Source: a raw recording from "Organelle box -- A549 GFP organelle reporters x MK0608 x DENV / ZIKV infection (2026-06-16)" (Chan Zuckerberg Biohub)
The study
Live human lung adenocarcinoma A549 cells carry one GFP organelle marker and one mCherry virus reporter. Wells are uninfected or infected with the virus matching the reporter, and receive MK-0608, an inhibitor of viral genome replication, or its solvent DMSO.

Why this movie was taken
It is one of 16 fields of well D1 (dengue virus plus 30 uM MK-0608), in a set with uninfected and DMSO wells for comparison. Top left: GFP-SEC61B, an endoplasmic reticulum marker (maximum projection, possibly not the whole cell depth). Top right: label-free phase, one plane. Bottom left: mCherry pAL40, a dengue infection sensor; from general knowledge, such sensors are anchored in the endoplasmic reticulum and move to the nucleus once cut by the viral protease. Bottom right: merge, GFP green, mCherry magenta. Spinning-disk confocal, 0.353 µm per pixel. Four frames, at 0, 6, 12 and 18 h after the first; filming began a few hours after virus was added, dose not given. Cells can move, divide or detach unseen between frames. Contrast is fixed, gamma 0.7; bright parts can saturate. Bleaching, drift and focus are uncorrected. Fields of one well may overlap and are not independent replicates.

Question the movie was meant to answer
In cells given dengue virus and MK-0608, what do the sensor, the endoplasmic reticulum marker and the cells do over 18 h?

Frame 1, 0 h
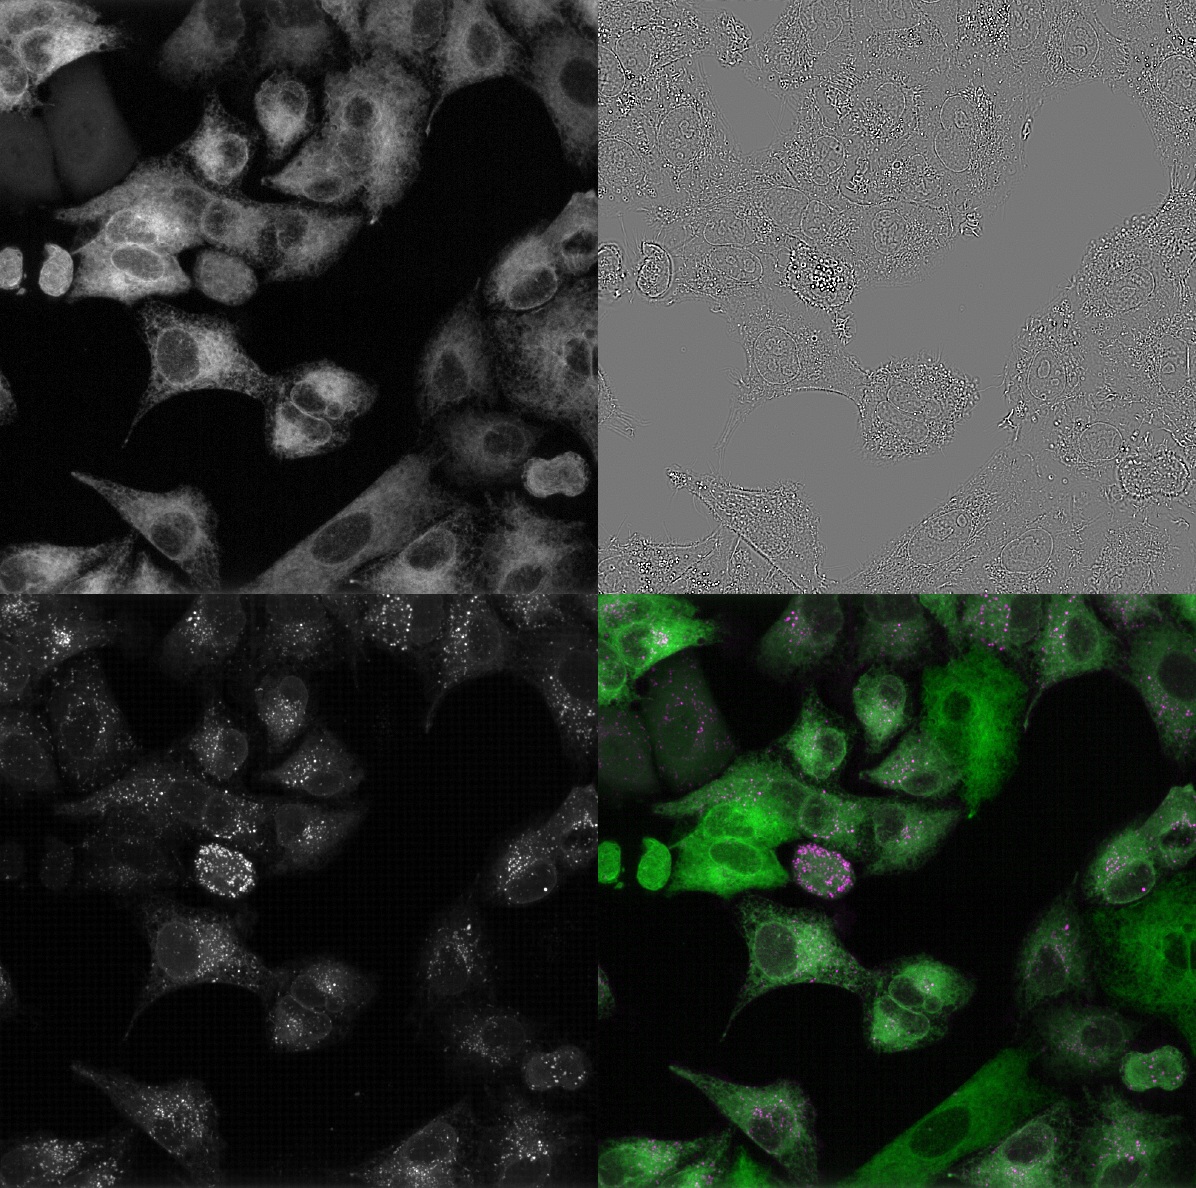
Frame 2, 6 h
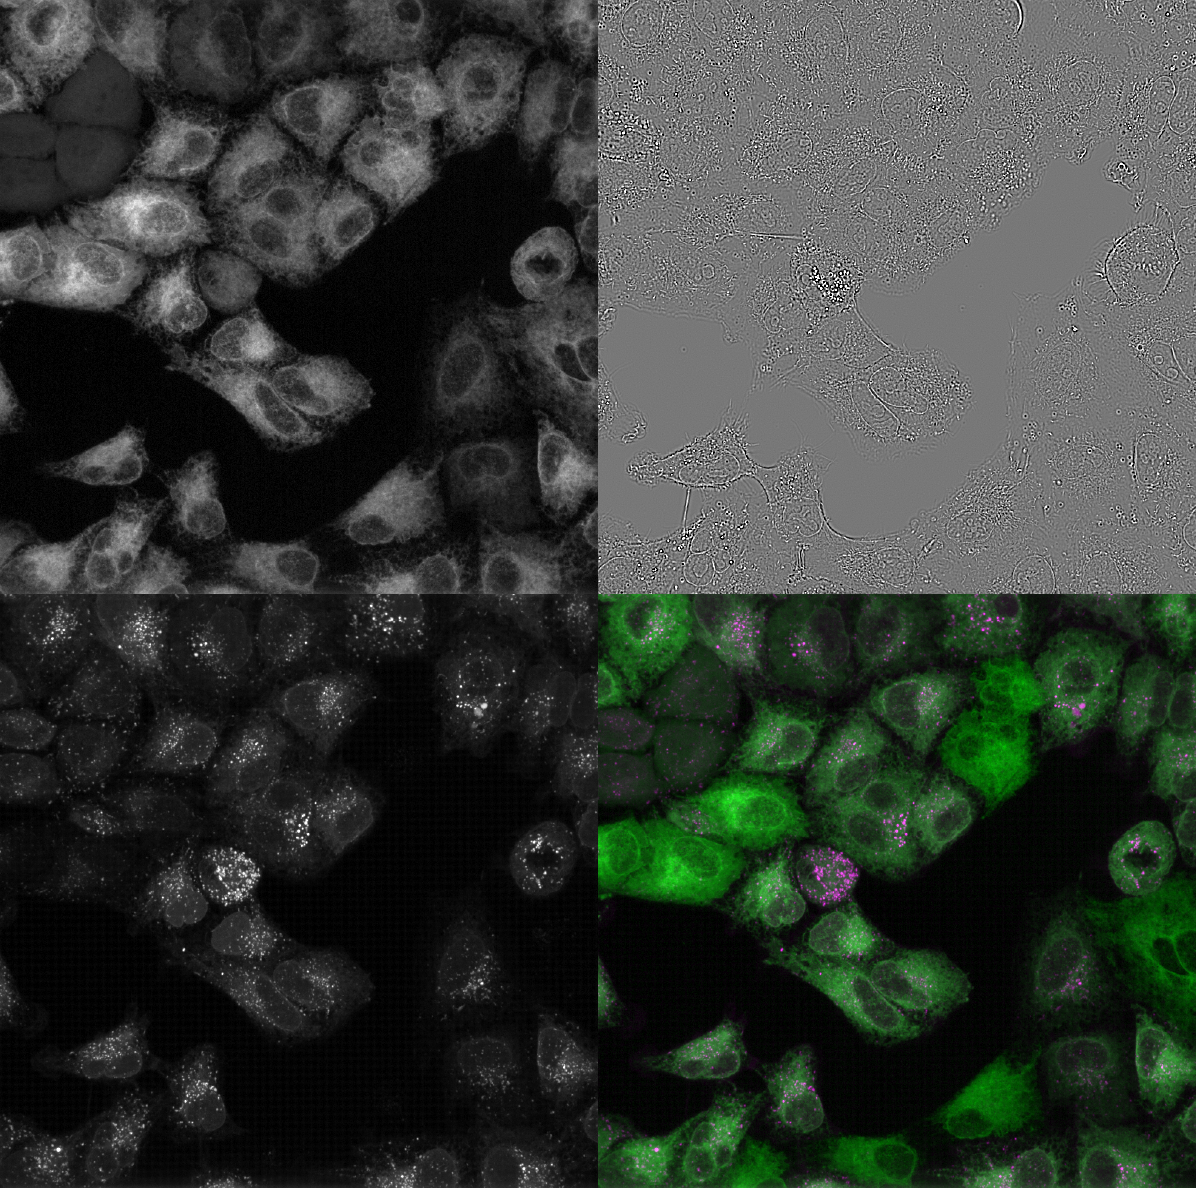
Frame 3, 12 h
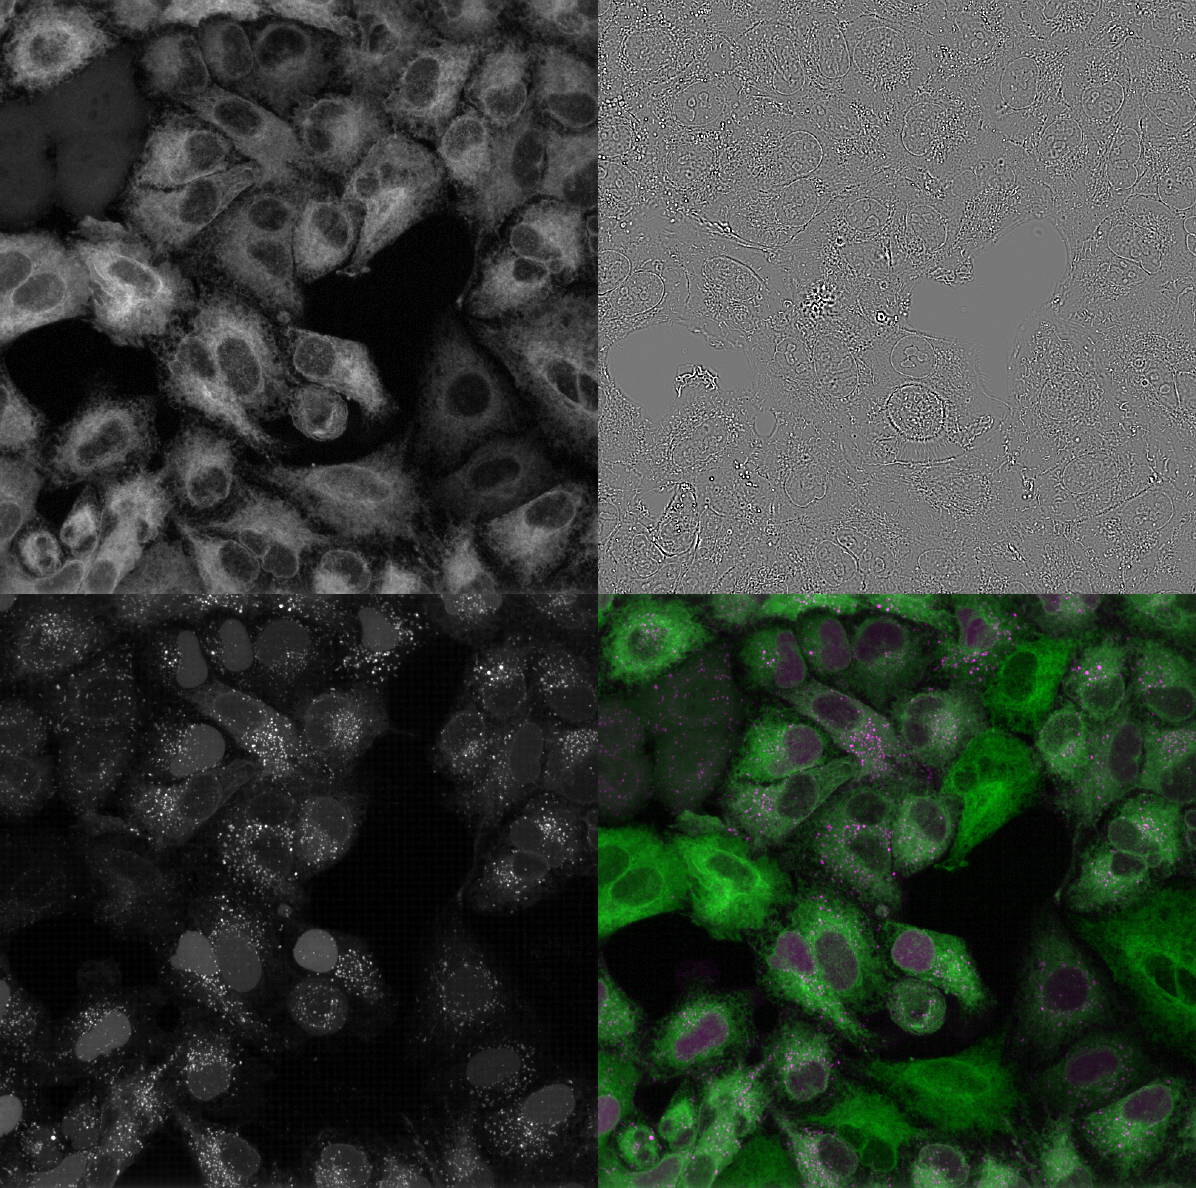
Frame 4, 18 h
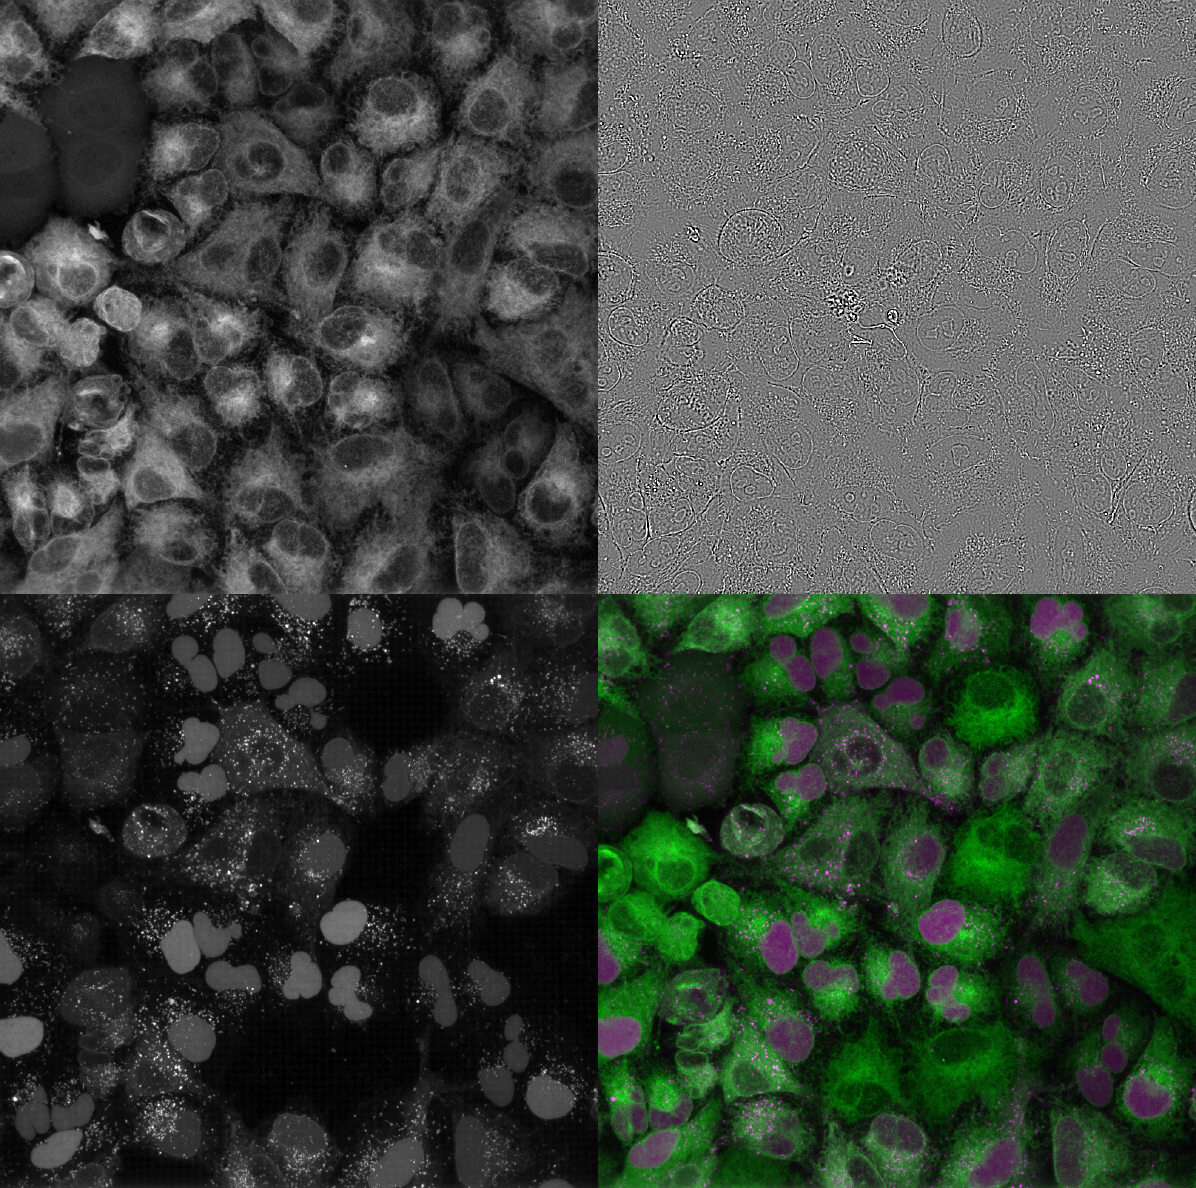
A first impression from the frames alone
ER condensation follows sensor cleavage and occurs mainly in the cells with the strongest nuclear mCherry. At 12 h about a dozen nuclei hold mCherry, yet SEC61B remains reticular. At 18 h about a third of positive cells, mostly the strongest, have a dense SEC61B mass beside the nucleus, while most weak positives resemble uninfected cells. From other work, flavivirus nonstructural proteins can gather ER. A viral-protein threshold is inferred. Longer time since infection would give the same pattern. If replication is partly blocked, this drug condition may separate protease activity from membrane remodelling better than an untreated infection does.

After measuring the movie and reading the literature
Drug-treated dengue cells: infection sensor outruns ER clumping
In one field of dengue-infected cells given a replication blocker, 13 of 32 cells whose infection sensor had reached the nucleus by 18 h also had endoplasmic reticulum clumped beside the nucleus, mostly the brighter ones, but the link to brightness did not repeat in another field, and a similar link in infected cells was already published.

The order claimed, sensor cutting before ER condensation in each cell, could not be tested: frames are 6 h apart and no cell was tracked. The link between condensation and sensor brightness did not repeat in either testable other field (D1_3 p=0.59; untreated C1_3 p=0.65).

What is seen: dengue-infected cells under the replication blocker MK-0608 hold two separable states at 18 h. On ER-only crops scored with identity hidden, 13 of 32 sensor-positive cells had a dense mass beside the nucleus, against 0 of 17 negative cells in the field and 2 of 81 uninfected cells. Those 13 had brighter nuclei (51 vs 28, p=0.006). Six lie in the former gap, where 6 of 6 positives had a mass, against 7 of 26 elsewhere; outside the gap the brightness link is a trend (p=0.11), and cells with masses have closer neighbours (p=0.010). At 12 h, 0 of 6 scorable positives had a mass.

Measurements against it: sensor brightness does not predict ER compactness in the main field (rho 0.12) and predicts less in D1_15 (rho -0.42). Field-level peak counts do not show a rise specific to this field. In the untreated field 2 of 4 positives had masses by 6 h, so the steps may be close together.

Without drug, masses are commoner: 22 of 28 positives at 12 h. Matched within 4 mCherry units, 14 of 20 untreated and 5 of 20 drug-treated cells had one (permutation p=2e-4). Nuclear sensor level alone therefore does not set ER state. Slower infection under drug, with less viral membrane protein behind an accumulating sensor, is the simplest cause, but it is inferred. A specific effect of MK-0608 rests on one well per arm and one untreated field; cells are not independent, and untreated crops are recognisable.

Maximum projection and crowding can brighten perinuclear ER and do so mildly in uninfected cells. They could inflate the counts, but hardly produce 13/32 against 0/17 and 2/81; nuclear area does not differ with mass in three fields. Saturation and focus are not the cause in the main field.

The nearest paper I opened already pairs a dengue protease sensor with an ER marker and shows perinuclear ER signal rising with nuclear sensor (PMC9640912). ER gathering by viral proteins is also known (PMC10754076), as is ER remodelling without RNA replication (PMC6714791). Only the matched comparison under MK-0608 was not found in print. It needs frequent imaging, NS3 and double-stranded RNA staining, and replicate wells.

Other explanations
1. Longer time since cleavage, with no threshold (about 45%, overlaps the main explanation). For: trend within the main field. Against, weakly: in both arms most positives were new in the last 6 h (main 10 to 28; C1_3 6 to 39), yet masses differ at matched mCherry. Onset inside the window is unknown. 
2. MK-0608 separates protease activity from ER remodelling beyond slowing infection (about 25%). For: 14/20 vs 5/20 matched. Against: one well per condition, one untreated field, cells not independent, different hours; in the 50-65 mCherry bin the 12 h ratio comparison is p=0.09. 
3. Local crowding, cell height or the maximum projection (main cause about 15%; contributes). For: masses sit in the crowded gap cluster (6/6) with closer neighbours (p=0.010); mild clouds in uninfected cells. Against: 0/17 negatives in the field, 2/81 uninfected; nuclear area does not differ with mass (p=0.22-0.69). 
4. A related cluster of cells infected together explains the link with brightness (about 30% for that link): outside the gap p=0.11. 
5. General expression level drives the absolute-intensity correlation (about 25%): the normalised ratio shows no correlation. 
6. Scorer bias (<5% for the contrast with uninfected cells; more for drug against untreated, whose strong masses are recognisable).

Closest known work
Nearest: PMC9640912 (opened at passages): FlavER, an ER-anchored dengue protease sensor with an ER marker in live U2OS cells. Perinuclear ER signal rises over 20 h and correlates strongly with nuclear reporter (Fig. 8A, B by text and caption). Same: sensor, ER rise, correlation. Differs: luminal marker, finer timing, no replication inhibitor in the passages read. Left as new: only the comparison at matched nuclear sensor with and without MK-0608. 
PMC10754076 (opened at passages): flavivirus gathers ER into perinuclear main replication compartments; NS1-4B suffice. Zika, HeLa; bortezomib and a lipid-synthesis inhibitor impair it. 
PMC6714791 (opened at passages): tick-borne encephalitis virus nonstructural proteins remodel ER without RNA replication; no sensor or drug. 
PMC11271582 (opened at passages): NS4B inhibitors block dengue vesicle-packet formation without a significant effect on polyprotein processing kinetics; a known separation with another drug class. 
PMC6508626 (not opened): abstract separates dengue RNA replication from organelle formation. PMC4862633 (not opened): MK-0608 (7DMA) inhibits Zika. 
No paper found comparing sensor cleavage with ER gathering under MK-0608.

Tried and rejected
A first nucleus segmentation caught mCherry puncta and was replaced. The peak/median ratio was unreliable alone: it rises beside dark gaps and falls as cell GFP rises (rho -0.50). Field-level peak counts separated only the untreated infected field. Hidden-identity scoring was added and found the visible positive case (C1_3, 22/28). Automatic seeds were edited by hand. Tracking single cells over 6 h gaps was not attempted. Some cells have no reporter (mCherry 0.45, e.g. 9, 15, 31) but counted as negative. Touching nuclei are sometimes merged. B1_3, C1_1, A1_7 and D1_13 were not opened.

